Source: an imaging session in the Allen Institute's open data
# VIP interneurons that wait several seconds to join a run

VIP interneurons in mouse visual cortex are known as cells that switch on with running. In this mouse they switched on late. When the animal set off, its legs and its pupil were halfway to their running levels in about half a second, but the VIP cells needed 3.6 s. The fastest sprints came and went with little effect on them. Once a run had settled into a cruise, however, the cells answered a missing image about three times as strongly as in its first seconds, and they burst together in large groups. Their activity also revealed which picture was being shown.

## The circuit and the experiment

VIP cells, named for the vasoactive intestinal peptide they make, are inhibitory neurons concentrated in the upper cortical layers. Other work has shown that they mainly inhibit somatostatin interneurons, which in turn inhibit pyramidal cells. Active VIP cells can therefore release the local circuit from inhibition. Somatostatin cells inhibit them back, and acetylcholine from the basal forebrain excites them during locomotion (Fu et al., 2014, Cell).

Here VIP cells carrying the calcium indicator GCaMP6f were imaged about 11 times a second in a seven-month-old male mouse, head-fixed but free to run. The recording covered primary visual cortex (V1) and the neighbouring lateral area (LM) together, each at 75, 150 and 225 µm deep. There were 129 cells, 76 in V1 and 53 in LM, counting cells that showed up in two planes only once. Activity is given as the percentage rise of fluorescence above a cell's baseline (ΔF/F).

For an hour, one of eight natural images flashed for 250 ms every 750 ms, and the mouse earned water by licking when the image changed. On 187 occasions a flash was omitted and the screen stayed grey. Five minutes of grey screen came before and after, and a film closed the session. The images were not those used in training, and this was the mouse's third session with them. It performed modestly, reporting 31% of 279 changes and licking on 10% of sham changes. It ran 56% of the time, in bouts that often opened with a sprint.

## Running recruits the cells slowly, and sprints recruit them poorly

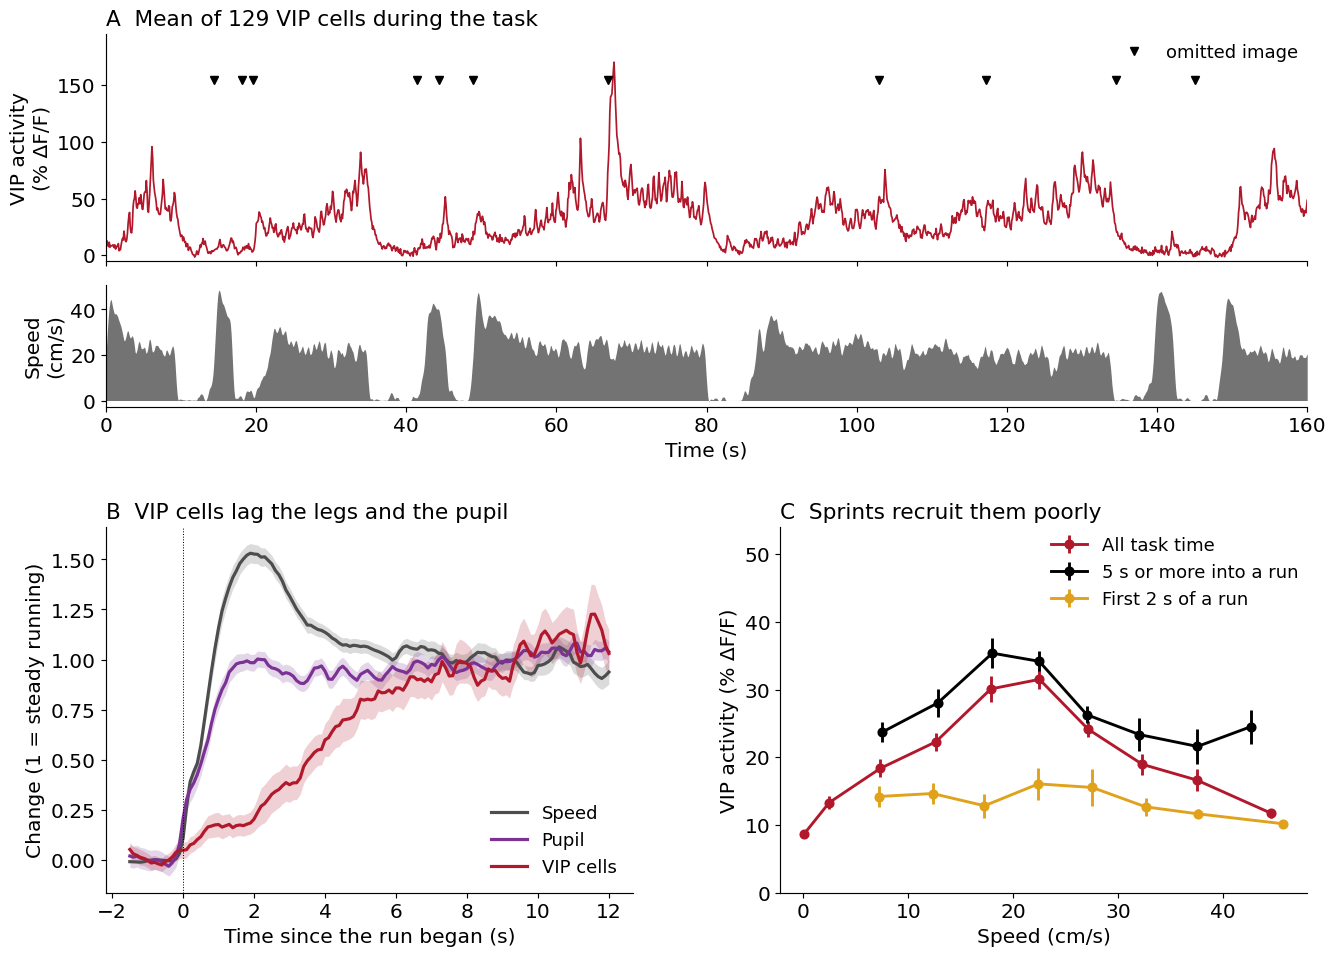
Across 158 runs, mean activity climbed from 8% to 30% ΔF/F. It reached the halfway point after 3.6 s (95% interval 2.8 to 4.4 s), against 0.5 s for speed and 0.6 s for the pupil (panel B). Between one and two seconds into a run, speed was near its peak of 34 cm/s and the pupil had almost finished widening, yet the cells had made only 17% of their climb. The lag was nearly the same in V1 and LM and in both halves of the session. Of the 129 cells, 113 were more active late in a run than early.

Activity also rose and then fell with speed (panel C). It averaged 9% in the standing mouse, 31% at a cruise of 15 to 25 cm/s, and only 14% above 35 cm/s. In all, 104 cells were reliably less active in sprints than at a cruise, and none showed the reverse. Timing explains part of this, since 69% of sprinting fell in the first three seconds of a run. Five seconds or more into a run, cruising still gave 35% and speeds above 30 cm/s gave 23%, although within any one run the gap averaged only 3 to 4 points.

A straight-line dependence on speed predicted only 8% of the variance of population activity in held-out data. Time since the run began predicted 26%, a humped speed curve 25% and pupil size, with its slow drift removed, about 20%. These predictors overlap, so the age of a run is a good marker of the cells' state without being its proven cause.

The indicator is too fast to create the lag, as the same cells reached their peak 0.8 s after an omission. The tissue shook no more in sprints than at a cruise, and the cells' resting brightness did not drop. The lag also appeared on the grey screen after the task, so it does not need images. Most runs followed licking, but the others recruited the cells no faster by any reliable margin. The opening sprint did matter. The half-rise took about 4 s in runs that opened above 35 cm/s, and 2 to 3 s in the fifth of runs that began more gently.

Cholinergic axons in cortex are known to become active, along with the pupil, before walking starts (Reimer et al., 2016, Nature Communications). Direct cholinergic drive alone should therefore recruit VIP cells promptly. One guess is that this drive must first overcome inhibition from somatostatin cells, and that the contest tips over several seconds. Another is that vigorous acceleration brings a suppression of its own.

## A missing image matters most once a run has settled

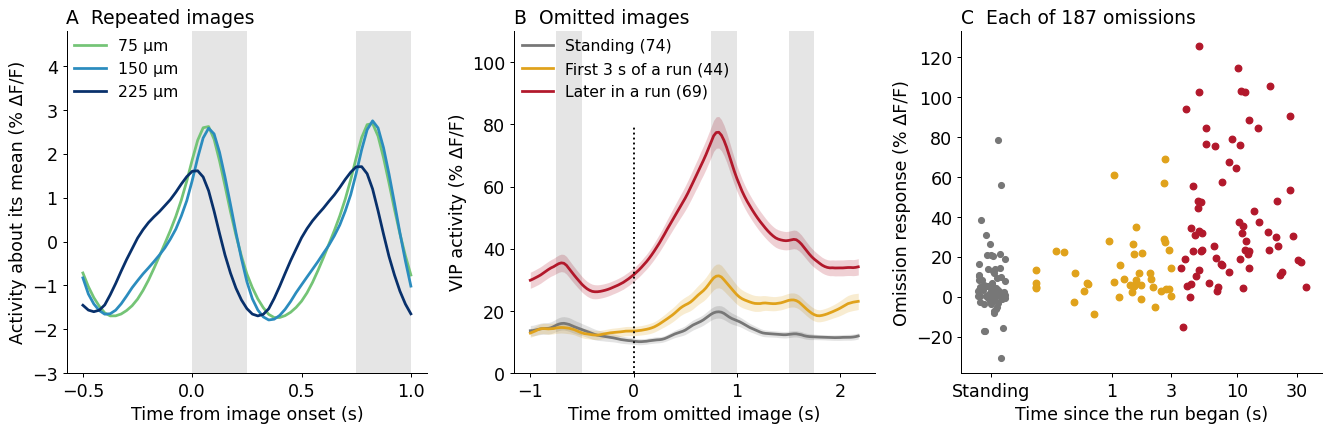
By their third session, the images already acted on VIP cells as familiar ones do. Activity rose during the grey gap in 104 cells and fell after the flash in 110, a ripple of about 3% ΔF/F (panel A, where shading marks flashes). When a flash was omitted, the rise continued until the next image cut it off, and 118 cells responded. This is the established pattern for familiar images, whereas novel images drive VIP cells directly (Garrett et al., 2020, eLife).

The average omission response, a rise of 20% ΔF/F, conceals great unevenness. Six omissions in ten left the population within the range seen for ordinary flashes. The strongest fifth supplied two thirds of the summed response.

The mouse's recent running separated weak responses from strong ones (panels B and C). The rise averaged 5% in the standing mouse, or 12% if it had not just been licking. It was 14% in the first three seconds of a run and 40% later on, a difference that held in both areas and both halves of the session. A typical omission strongly activated 2% of the cells during standing, 5% early in a run and 22% later.

Speed explains part of this, because early omissions mostly caught the mouse moving slowly or sprinting, and later ones caught it cruising. Between 15 and 30 cm/s the gap was about twofold, 21% for 12 early omissions against 43% for 54 later ones. A modest link with run age survived allowing for the humped effect of speed, pupil size and time in the session (rank correlation 0.3).

Running was not strictly required, since two large responses occurred in the standing mouse. Nor was it sufficient, since some omissions deep into a run did almost nothing.

The probable mechanism is release from suppression. VIP cells in V1 are known to be suppressed by high-contrast stimuli (Millman et al., 2020, eLife). Each flash would push them down, and a longer gap would let them climb as far as their background drive allows. On this reading, the size of the response mostly reports how excitable the cells were at that moment. The recording cannot exclude an added signal of violated expectation.

## The deepest cells move first

Cells at 225 µm ran about 70 ms ahead of those at 75 µm in the flash cycle (panel A above). They began to recover earlier in the grey gap and peaked at about image onset. The lead appeared separately in V1 (83 ms) and LM (65 ms). There was no steady gradient, as cells at 150 µm were late in V1 but early in LM.

Deep cells also led on the much slower scale of a run. Within the first three seconds, the median deep cell had reached 43% of its eventual increase, compared with 25% for the shallowest cells. This trend was reliable in V1 but not in LM alone. Across cells, those early in the flash cycle tended to be early in a run (rank correlation of size 0.37). The shallowest cells instead gave larger omission responses, with medians of 15 to 18% in the two areas, against 7 to 9% at 225 µm.

A plausible guess is that deeper VIP cells sit closer to threshold, so that any rising input engages them sooner, while superficial cells wait for a strong collective push. Each depth was sampled by one field per area, so this difference needs confirming in other mice.

## The population knows the image, but updates slowly

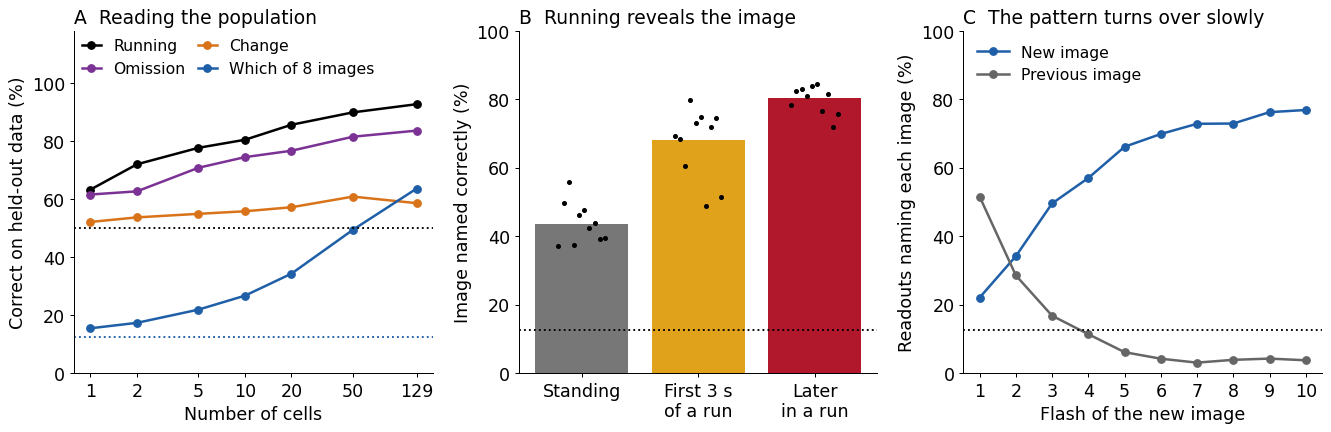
A handful of cells was enough to report the broad state of affairs (panel A, where dotted lines mark chance). Five randomly chosen cells told running from standing with 78% accuracy on held-out data, and an omission from a flash with 71%. All 129 reached 93% and 84%.

Image identity was spread far more thinly. Although 96 cells distinguished the images, identity explained only 3% of the median cell's variance. One cell named the image on 16% of flashes, where chance is 12.5%. Ten cells reached 27%, fifty reached 49% and the whole population 64%, with no sign of levelling off. Running and pupil alone gave 17%, so the code was not a by-product of those reactions to the pictures. Thirty deep cells did better than thirty superficial ones, at 46% against 35%.

Accuracy was 44% in the standing mouse, 68% early in a run and 80% later (panel B). Part of this benefit simply reflects more activity to read. Even during standing, a long-repeated image was named about 40% of the time when the cells were quietest and 80% when they were most active.

The pattern lagged behind the screen (panel C). On the first flash of a new image, the population pointed to the previous image 52% of the time and to the new one only 22%. The new image reached 66% by its fifth flash. Lingering calcium accounts for much of this delay. With a one-second decay discounted, about 60% of the shift came with the first flash, and the shift reached 90% three seconds later.

The size of the omission response did not depend on which image was missing, in line with a report that it is not stimulus-specific (Najafi et al., 2025, iScience). The pattern across cells still named that image 45% of the time, but it was also the image just seen, so this may be only a lingering trace.

Each VIP cell probably inherits a weak image preference from the pyramidal and somatostatin cells around it. Short-term adaptation in those inputs could supply the slow part. VIP responses are known to build over seconds of continued stimulation (Heintz et al., 2022, Nature Communications).

## Quiet cells burst together, sometimes in one area alone

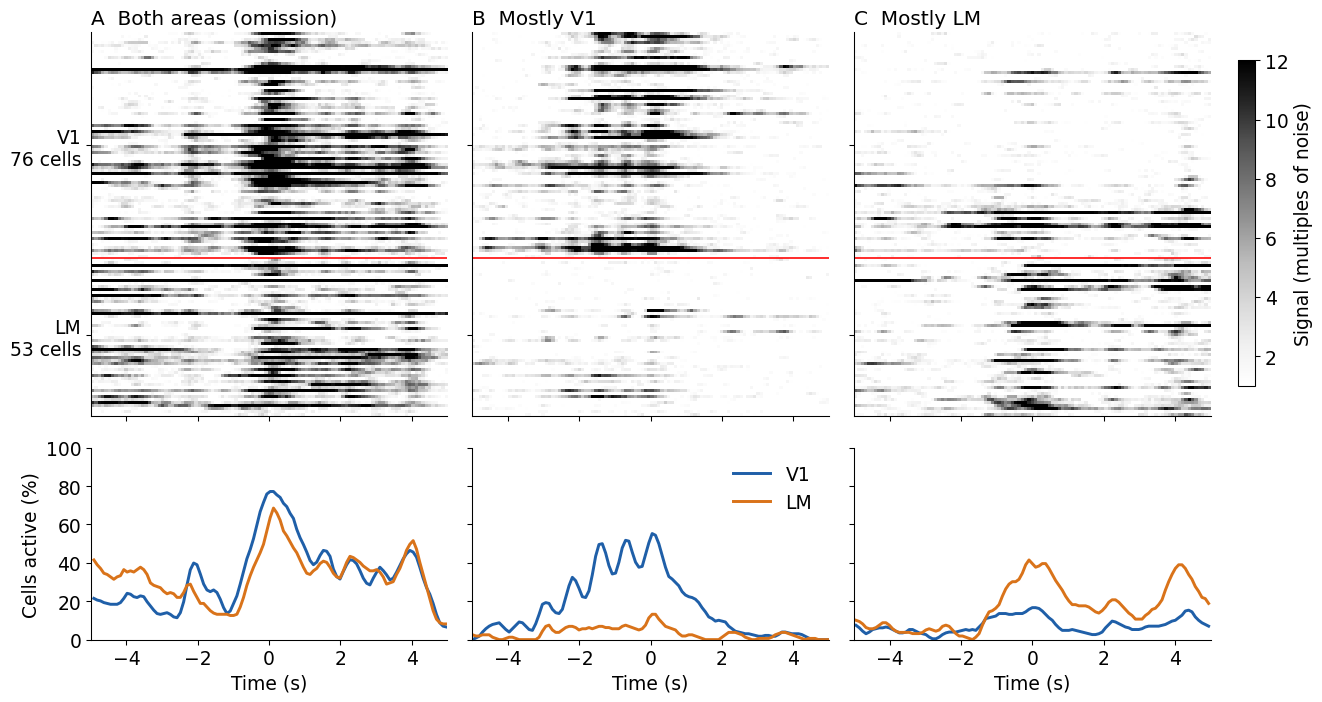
Single cells were sparsely active. The median cell produced 3.2 clear calcium transients a minute, each about 0.6 s wide and 80% ΔF/F high. Its rate rose from 1.0 a minute during standing to 2.1 early in a run and 5.0 later. At a typical moment, 6% of cells were clearly above their noise.

Yet 96 times in the hour, more than 40% of the cells were active together, for a median of 1.8 s. With their timing shuffled, the same cells never exceeded 24%. Eighty of these bursts fell in runs more than three seconds old, which made up 42% of the task. Thirty-nine followed an omission, so most bursts needed no missing image.

Most bursts spanned both areas (panel A), but some stayed largely within one (panels B and C). When a group of 26 cells burst, an equal group in the other area failed to reach half that level 17% of the time. For a second group in the same area, the failure rate was 2%. The activity of two such groups correlated at 0.91 to 0.92 within an area and at 0.73 across areas. The gap widened once running, pupil, eye position, licking, stimuli and tissue motion were allowed for (0.88 to 0.89 against 0.61). Even when compared only with cells at other depths, 121 of the 129 cells followed their own area more closely.

The VIP population therefore carries both a shared signal and a local one that extends through the imaged depths. Local amplification is a possible source of the second. VIP cells that silence somatostatin cells relieve their neighbours of inhibition, and some VIP cells release acetylcholine onto one another (Granger et al., 2020, eLife). Separate inputs to the two areas, or to the parts of the visual field they covered, could produce the same pattern.

## The cells fall quiet as the mouse stops to drink, and do not predict success

The event that mattered to the mouse barely registered. An image change added about 2% ΔF/F to the flash response, reliably so in 24 cells. The whole population told a change from a repeat with only 59% accuracy. Activity just before a change did not predict whether the mouse would report it (49% correct). The state that favoured the VIP cells brought no better performance either: the mouse caught 29% of changes in settled runs and 42% while standing.

After a hit, as the mouse stopped to drink, activity fell from 23% to 9%. It declined in 101 cells and rose slightly in three, all in the shallowest V1 field. After a miss it hardly changed. Stopping explains much of the fall, although rewarded stops left activity lower (about 8%) than stops without licking (16%). Hits made from a standstill moved activity only from 7% to 8%.

This contrasts with the cortex-wide activation of VIP cells by reward seen during early learning of an auditory task (Szadai et al., 2022, eLife). A well-practised mouse may expect its water too firmly to produce that signal. The loss of running drive could also hide a small reward response, although hits from a standstill showed little sign of one.

## The pupil is a partial guide, and the cells surge when the images stop

Over seconds, the pupil and the VIP cells were loosely coupled. In the standing mouse they correlated at about 0.3, with the cells leading by about half a second. Over the hour they parted ways. The pupil widened by 18% between the first and last ten minutes, while mean activity fell from 25% to 17%, partly because the mouse ran less. The pupil was also as wide in sprints as at a cruise, when the cells were twice as active.

The eyes marked the same two phases of a run as the cells did. Rapid gaze shifts occurred 21 times a minute in the first three seconds and 7 times a minute afterwards. VIP activity was thus highest when gaze was steadiest, and gaze shifts themselves brought no consistent response.

When the flashes ended, activity surged to an average of 102% for half a minute and was still 35% three to five minutes later. In the standing mouse, it was about four times its task level (34% against 9%), and 119 cells shared the increase. The closing film drew brief surges of its own, then brought standing activity back to its task level. This fits a rebound from an hour of suppression by images. However, the start of the flashes had not lowered activity in settled runs. The surge on grey also happened just once, and the first half-minute of the recording was similarly active, so a general reaction to altered circumstances is possible.

## What this suggests about the circuit

In this one mouse, VIP cells dipped after each repeated image and were lifted by sustained, moderate running. During the task, they were most active when a gap in the images met a cruise already several seconds old. Somatostatin and pyramidal cells were not recorded, so the consequences are conjecture. If VIP activity disinhibits cortex as other work indicates, that release would build gradually during steady travel and could occur in one visual area at a time. The same unexpected event would then have very different effects on cortex, depending on what the animal had been doing for the previous few seconds.

